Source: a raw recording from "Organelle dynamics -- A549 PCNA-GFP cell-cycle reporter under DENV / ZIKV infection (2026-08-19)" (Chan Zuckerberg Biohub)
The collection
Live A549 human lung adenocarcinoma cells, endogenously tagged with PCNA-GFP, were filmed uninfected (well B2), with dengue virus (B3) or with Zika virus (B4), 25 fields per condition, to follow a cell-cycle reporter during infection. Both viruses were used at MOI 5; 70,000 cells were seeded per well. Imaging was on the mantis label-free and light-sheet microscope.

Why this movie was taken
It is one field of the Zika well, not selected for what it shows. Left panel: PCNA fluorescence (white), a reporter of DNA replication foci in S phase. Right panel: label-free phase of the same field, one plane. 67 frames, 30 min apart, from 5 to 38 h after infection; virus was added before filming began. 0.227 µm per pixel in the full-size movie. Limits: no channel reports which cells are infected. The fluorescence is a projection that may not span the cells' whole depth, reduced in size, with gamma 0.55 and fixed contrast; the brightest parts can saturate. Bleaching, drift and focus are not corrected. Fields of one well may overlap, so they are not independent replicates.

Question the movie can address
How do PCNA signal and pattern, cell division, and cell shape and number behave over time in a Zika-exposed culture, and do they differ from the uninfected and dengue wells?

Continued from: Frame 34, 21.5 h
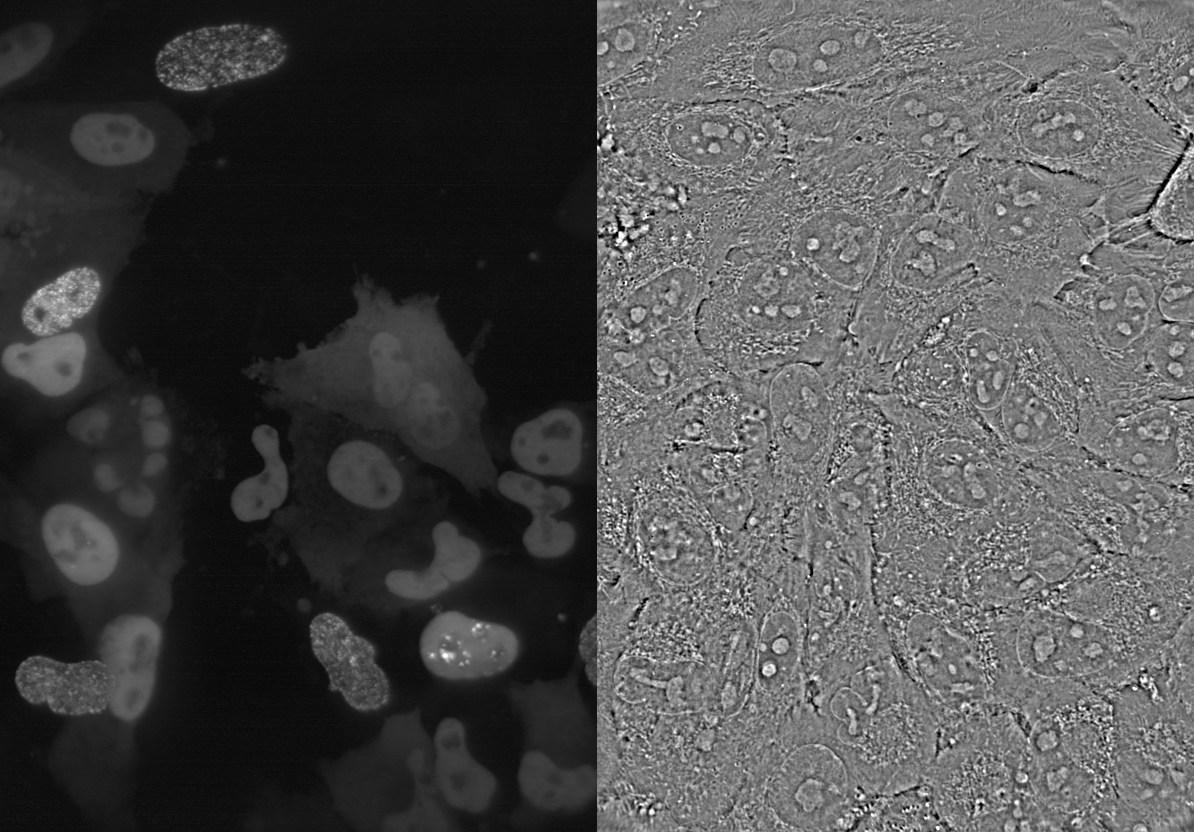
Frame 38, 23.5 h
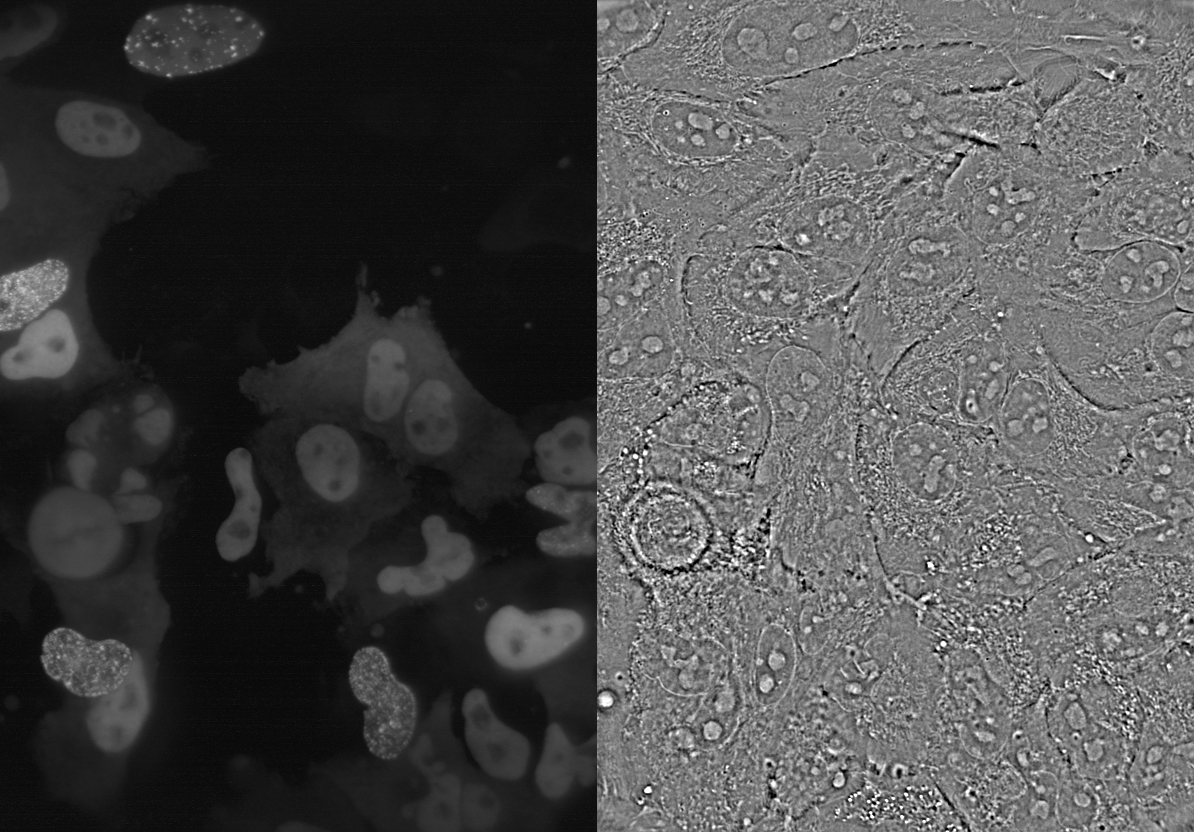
The left cell below the multinucleated one has gone from G2 to metaphase. Its nucleus was intact at 22.5 h, PCNA had spread through the cell by 23 h, and by 23.5 h it is a sphere crossed by a faint PCNA-poor bar, probably the metaphase plate. It entered S near 7 h and finished near 19.5 h, so S lasted about 12.5 h and G2 about 3.5 h. With the left-edge cell's 4.5 h, this is the second long G2, but two cells are no evidence of a virus effect. The left-edge cell itself has a re-formed, PCNA-filled nucleus by 22 h, so its long G2 ended in prompt nuclear import.

The uppermost nucleus gathered PCNA into larger, separate foci by 23 h, then lost most within 30 min, ending an S phase of about 12 h that began near 11.5 h. The lower-right nucleus lost its last dots, supporting G2, while a deeply bent right-edge nucleus gained fine foci, entering S despite its shape. At 23 h an untagged cell at upper right showed a metaphase plate.

The central pair's nuclei have kept concentrating PCNA and drawn apart, but cytoplasmic PCNA persists, so import remains slow. The multinucleated cell survives without replication foci.

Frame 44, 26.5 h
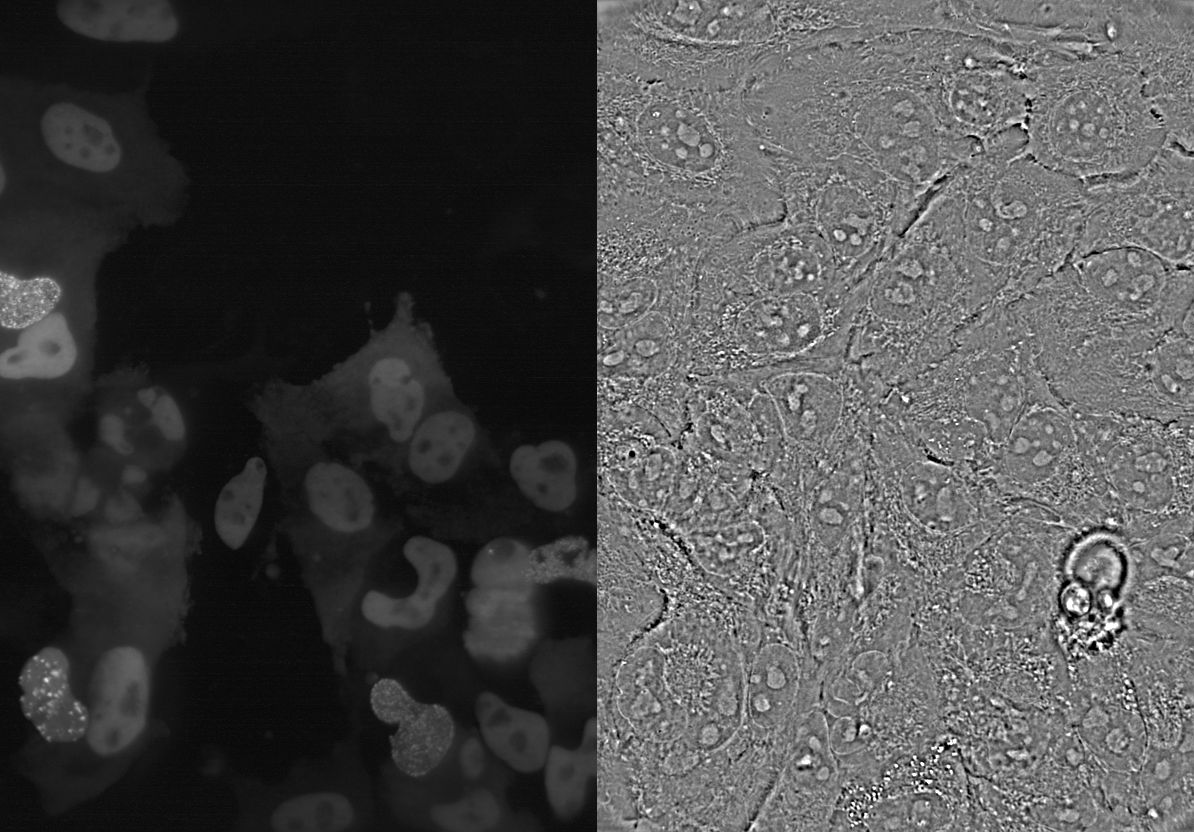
The first cell to look as if it is dying does so from mitosis. The bright lower-right cell, in probable G2, leaks PCNA into its cytoplasm at 24.5 h and fills evenly by 25 h as its nuclear envelope breaks down. It then shrinks into a rough, blebbing mass by 25.5 h and now has a large smooth bleb and a cluster of refractile vesicles. Earlier dividing cells also blebbed, but they were two respreading bodies by a comparable stage; this one shows no clear partition or re-formed nucleus, so mitotic death seems more likely than disordered cytokinesis. Zika is one possible cause, alongside spontaneous mitotic failure and imaging stress.

The left metaphase cell split into two bodies by 24 h, so it did begin a bipolar division. Both have flattened, but distinct PCNA-filled nuclei are still hard to find in either, so import seems slow. The lower-left nucleus has resolved fine foci into larger ones, advancing toward late S. The uppermost cell lost its last dots by 24 h and remains in probable G2, already longer than most earlier cells. An untagged cell above the centre rounded at 24.5 h and had respread by 26 h.

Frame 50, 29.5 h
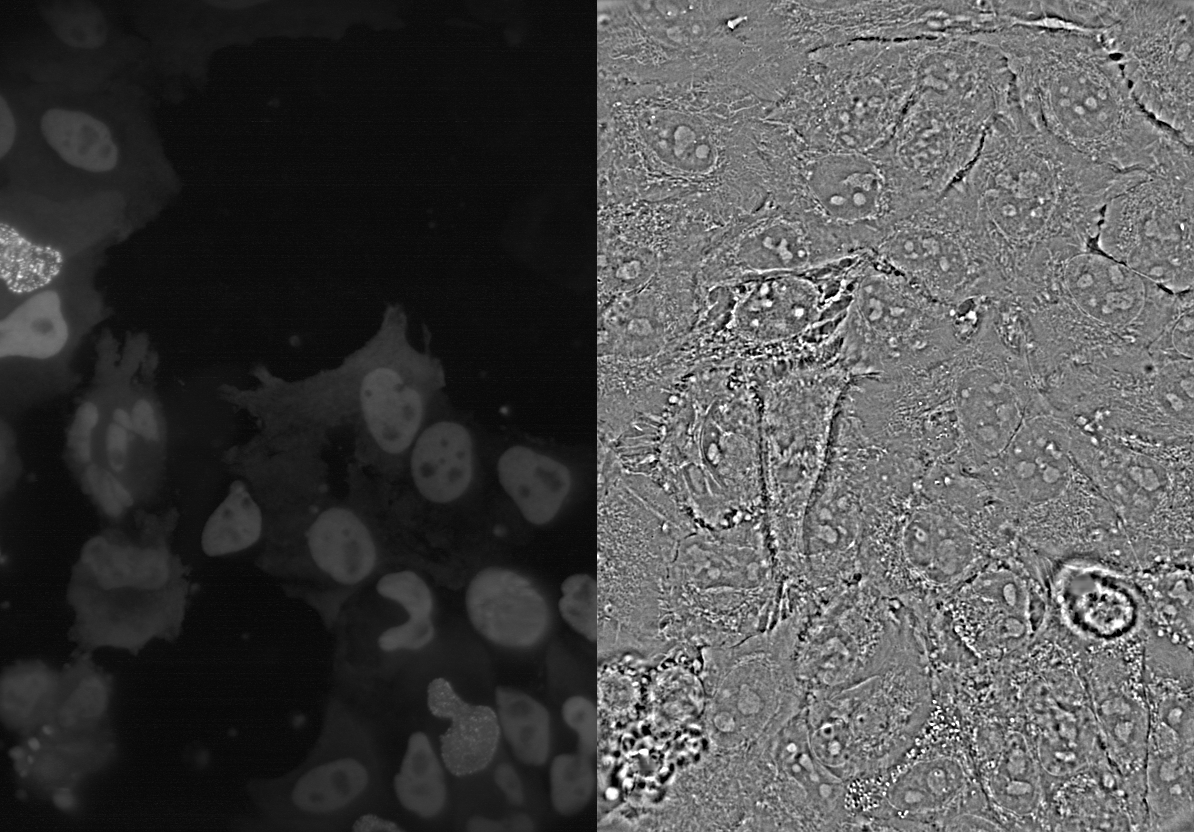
Mitosis and death now occur side by side. At lower left, one of two touching nuclei lost its late-S foci by 27 h; its neighbour had shown even PCNA without foci since 5 h. By 28.5 h one cell is smooth and filled with released PCNA, so it is in mitosis, while the other blebs around a small, bright, shrunken nucleus that has given way to bright fragments by 29 h, as in apoptosis. The mitotic cell has split into two bodies by 29 h, and PCNA is gathering in at least one. It is probably the cell that had just replicated, and the dying one its neighbour, though they overlapped.

The uppermost cell rounded by 27 h, a G2 of about 3 h, divided in two by 27.5 h and had importing nuclei by 28 h. Two untagged cells in mitosis at 28.5 h have respread. Normal exits therefore continue. One daughter of the former left metaphase cell concentrates PCNA late, in one broad, lobed nucleus; its sister was last seen at the left edge.

The earlier dying cell remains a smooth, refractile sphere. The multinucleated cell and that lobed daughter have pulled in their edges, as has a PCNA-negative neighbour whose nucleus stays intact, drawn in since 27.5 to 28 h. Weakened adhesion, cell stress or pulling by neighbours could explain this; an early Zika cytopathic effect is possible but untested here.

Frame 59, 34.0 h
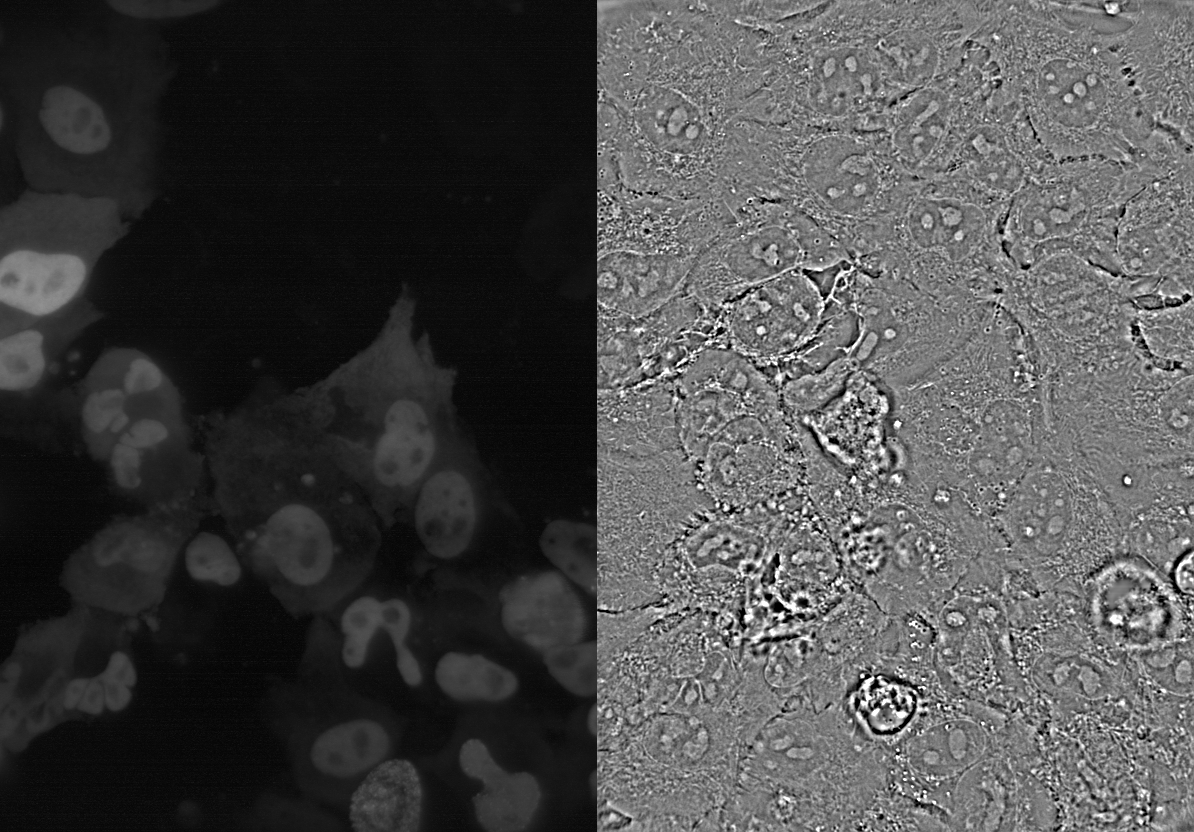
Cell loss is now more evident, while others still complete replication and mitosis. Beside the drawn-in PCNA-negative cell, which keeps its nucleus, a second one tapered at 29.5 to 30 h as its nucleoli vanished, flattened without a clear nucleus, and collapsed into a blebbing, refractile mass at 32 h; it may have died after a failed mitosis or from interphase. Another blebbing cell below condensed into a sphere by 33 h. At lower left the dying cell is a detached sphere with bright fragments, while the mitotic daughters respread, one with a cluster of finger-like PCNA-filled lobes, so it survived a faulty mitosis. The first dying cell still holds diffuse PCNA, arguing against complete membrane rupture. An untagged cell at upper right divided normally at about 31 h.

The bright upper-left-edge nucleus coarsened its foci by 32 h, then became even by 33 h, ending an S phase of about 15 h, against roughly 12 h earlier. The bent lower nucleus is the lobed daughter that gained foci at 10 h; its fine foci faded by about 32 to 33 h without my seeing large late-S foci, so its replication was very slow or stalled. The horseshoe nucleus, from the kidney-shaped cell's faulty division, stretched into linked lobes without replicating.

Late Zika cytopathic effect could explain these deaths, but mitotic errors, crowding or imaging stress remain alternatives.

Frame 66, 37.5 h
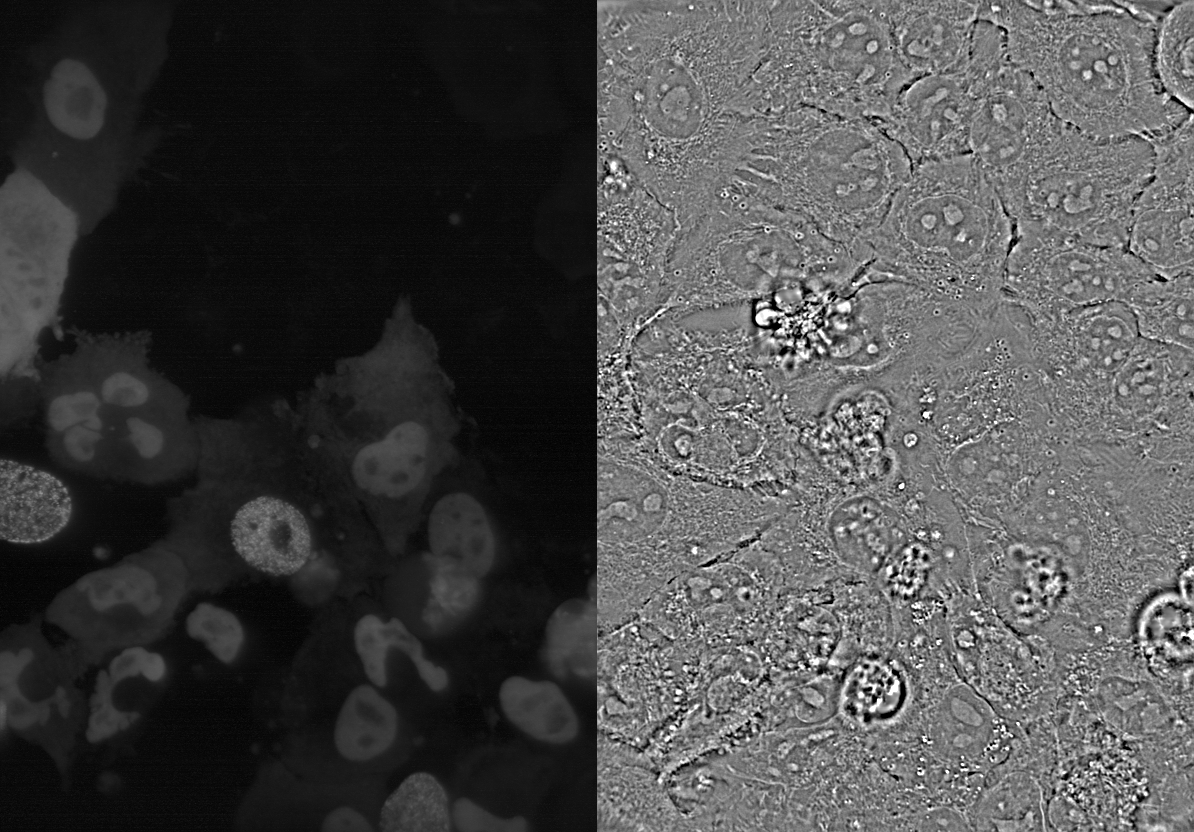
Replication, a slow mitotic exit and death now coexist in neighbouring cells. The central cell enters S phase: its even PCNA gains faint dots at 34.5 h and dense foci by 35 h, which persist, so replication can still start and continue this late. This is the triangular cell's lower daughter, formed near 10.5 h, so its G1 lasted about 24 h against 4 to 5 h in the lobed and notched pair.

The bright upper-left-edge cell, which finished replication near 33 h, is a sphere with released PCNA by 35 h, giving a G2 of about 2 h. Its touching partner's nucleus stays intact at that moment, so the two are separate cells. The sphere respreads with a blebbing margin by 36 h, yet at 37.5 h PCNA still fills a flat cell, broken only by small PCNA-poor patches. Earlier daughters usually resumed import within an hour, so defective nuclear re-formation or mitotic slippage is possible.

Above centre, the PCNA-negative cell that drew in near 28 h, its nucleus still visible at 37 h, breaks into refractile blebs by 37.5 h, resembling apoptosis from interphase after many hours of contraction. The multinucleated cell has respread, so its earlier contraction was reversible rather than a commitment to death. A Zika effect remains plausible but untested without infection labelling.

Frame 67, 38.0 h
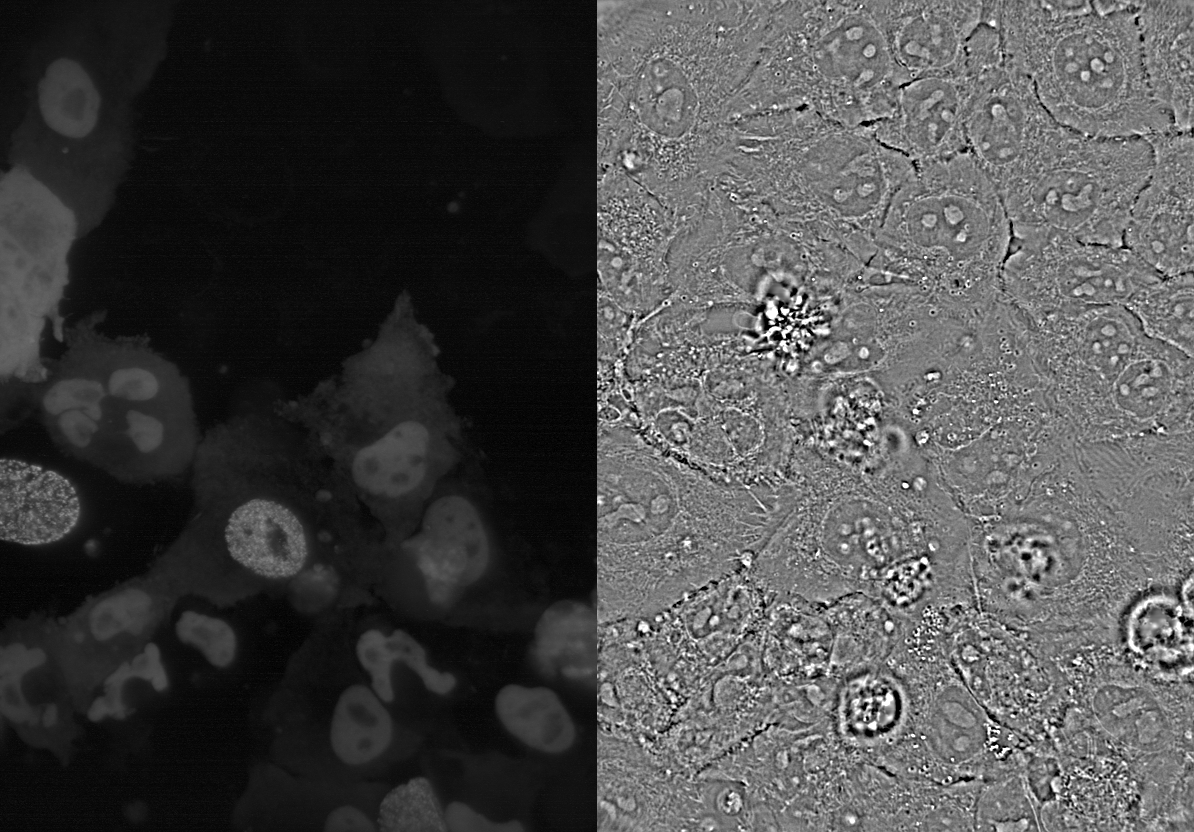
Little changes in the last half hour, and the culture ends in a mixed state, with replication continuing beside failed mitoses and dead cells. The central nucleus keeps dense, fine PCNA foci about 3 h after they formed, so replication is sustained. The left-edge nucleus also remains in S phase. The upper-left-edge cell still shows diffuse PCNA without clear nuclei about 2 h after respreading, which strengthens the case for faulty nuclear re-formation or mitotic slippage.

The dying PCNA-negative cell collapses from rounded blebs into a spiky, refractile mass, supporting death. At right, a granular body carrying diffuse PCNA now overlaps an intact nucleus, probably dead-cell remains resting on a living neighbour. The multinucleated cell stays spread, its nuclei lacking foci, while the irregular lower-left nucleus bends further without fragmenting.

Cycling therefore persists to 38 h despite late losses; attributing those losses to Zika requires the control wells and an infection marker.

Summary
PCNA clamps DNA polymerases to their template, so foci mark S phase, even nuclear signal fits G1 or G2, and spread through the cell marks nuclear-envelope breakdown. At 5 h, about half of the tagged nuclei were replicating. Foci consolidated and disappeared abruptly, usually within one or two frames. S phase lasted about 12 h in three cells followed from start to finish and about 14 to 15 h in two later ones. Mitosis came 1.5 to 2.5 h afterwards until about 19 h, and most daughters re-formed importing nuclei within about an hour. Two probable sisters entered S after 4 to 5 h of G1.

From about 17.5 h, faulty mitoses became more evident: one cell formed about six nuclei by 20 h, another gave three, and others resumed nuclear import slowly. Normal divisions continued beside them, in the uppermost tagged cell at 27 to 28 h and in untagged cells until at least 31 h. A probable mitotic death began near 25 h, a cell died with a shrinking, fragmenting nucleus at 28.5 h, and PCNA-negative cells died from 31.5 h on. Replication still began at 34.5 to 35 h. At 38 h most cells remained spread, but only about three tagged nuclei had foci.

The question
In this field, exposure did not impose general early arrest. Later, the share of nuclei with foci fell from about 49% (5 to 8.5 h) to 19% (33 to 38 h), field-mean PCNA fell by about a third after 14.5 h, and about six refractile dead cells lay in view at 38 h. G2 reached 3 to 4.5 h in four cells but was 1.5 to 2 h in two later ones, so there is no steady trend.

Three uninfected fields differed: tagged nuclei rose in each (roughly 10 to 19, 8 to 14 and 14 to 23), foci stayed in about 23 to 40% of nuclei, mean PCNA rose, and at most one dead cell lay in view at 38 h. A second Zika field and the dengue field lost tagged nuclei and held about seven to nine dead cells at 38 h. Sustained cell loss is therefore the clearest difference from control; this field shows it mildly. Long G2 is not such a difference, since one uninfected field had G2 phases of about 2 to 7 h. These are rough counts from few fields, one well per condition, with the uninfected fields starting sparser. They cannot show which cells were infected or rank Zika against dengue; that needs all fields and an infection marker. In other work, wild-type A549 cells given low doses of Zika largely survived for six days because RIG-I signalling protected them (PMC7349056), so which cells die here is worth asking.

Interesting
1. Tagged nuclei change from mostly oval to often bent, lobed or horseshoe-shaped, and the lobed and horseshoe nuclei can be followed back to irregular divisions. Zika draws actin, tubulin and vimentin around the nucleus (PMC10766649), which could bend others. But an uninfected field also gained lobed nuclei after divisions from about 28 h, some of which replicated, so shape alone is weak evidence for virus. Test: stain viral envelope, vimentin and lamin, and score shape against infection and division history.

2. Cell-cycle times spread widely. The lobed daughter kept fine foci from 10 h to about 32 to 33 h without a late-S pattern, and one daughter waited about 24 h in G1, while the multinucleated cell never replicated. A549 cells carry wild-type p53, so arrest after missegregation is possible; crowding or virus could also act. Confidence in the times is fair, in the cause low. Test: p21 staining, EdU and p53 knockdown.

3. Some late mitotic exits leave PCNA cytoplasmic for 2 h or more, from slow envelope rebuilding, leaky nuclei or slippage. An uninfected field appears to show a divided pair doing the same, so this need not be viral. Test: lamin, chromatin and import reporters, with matched controls.

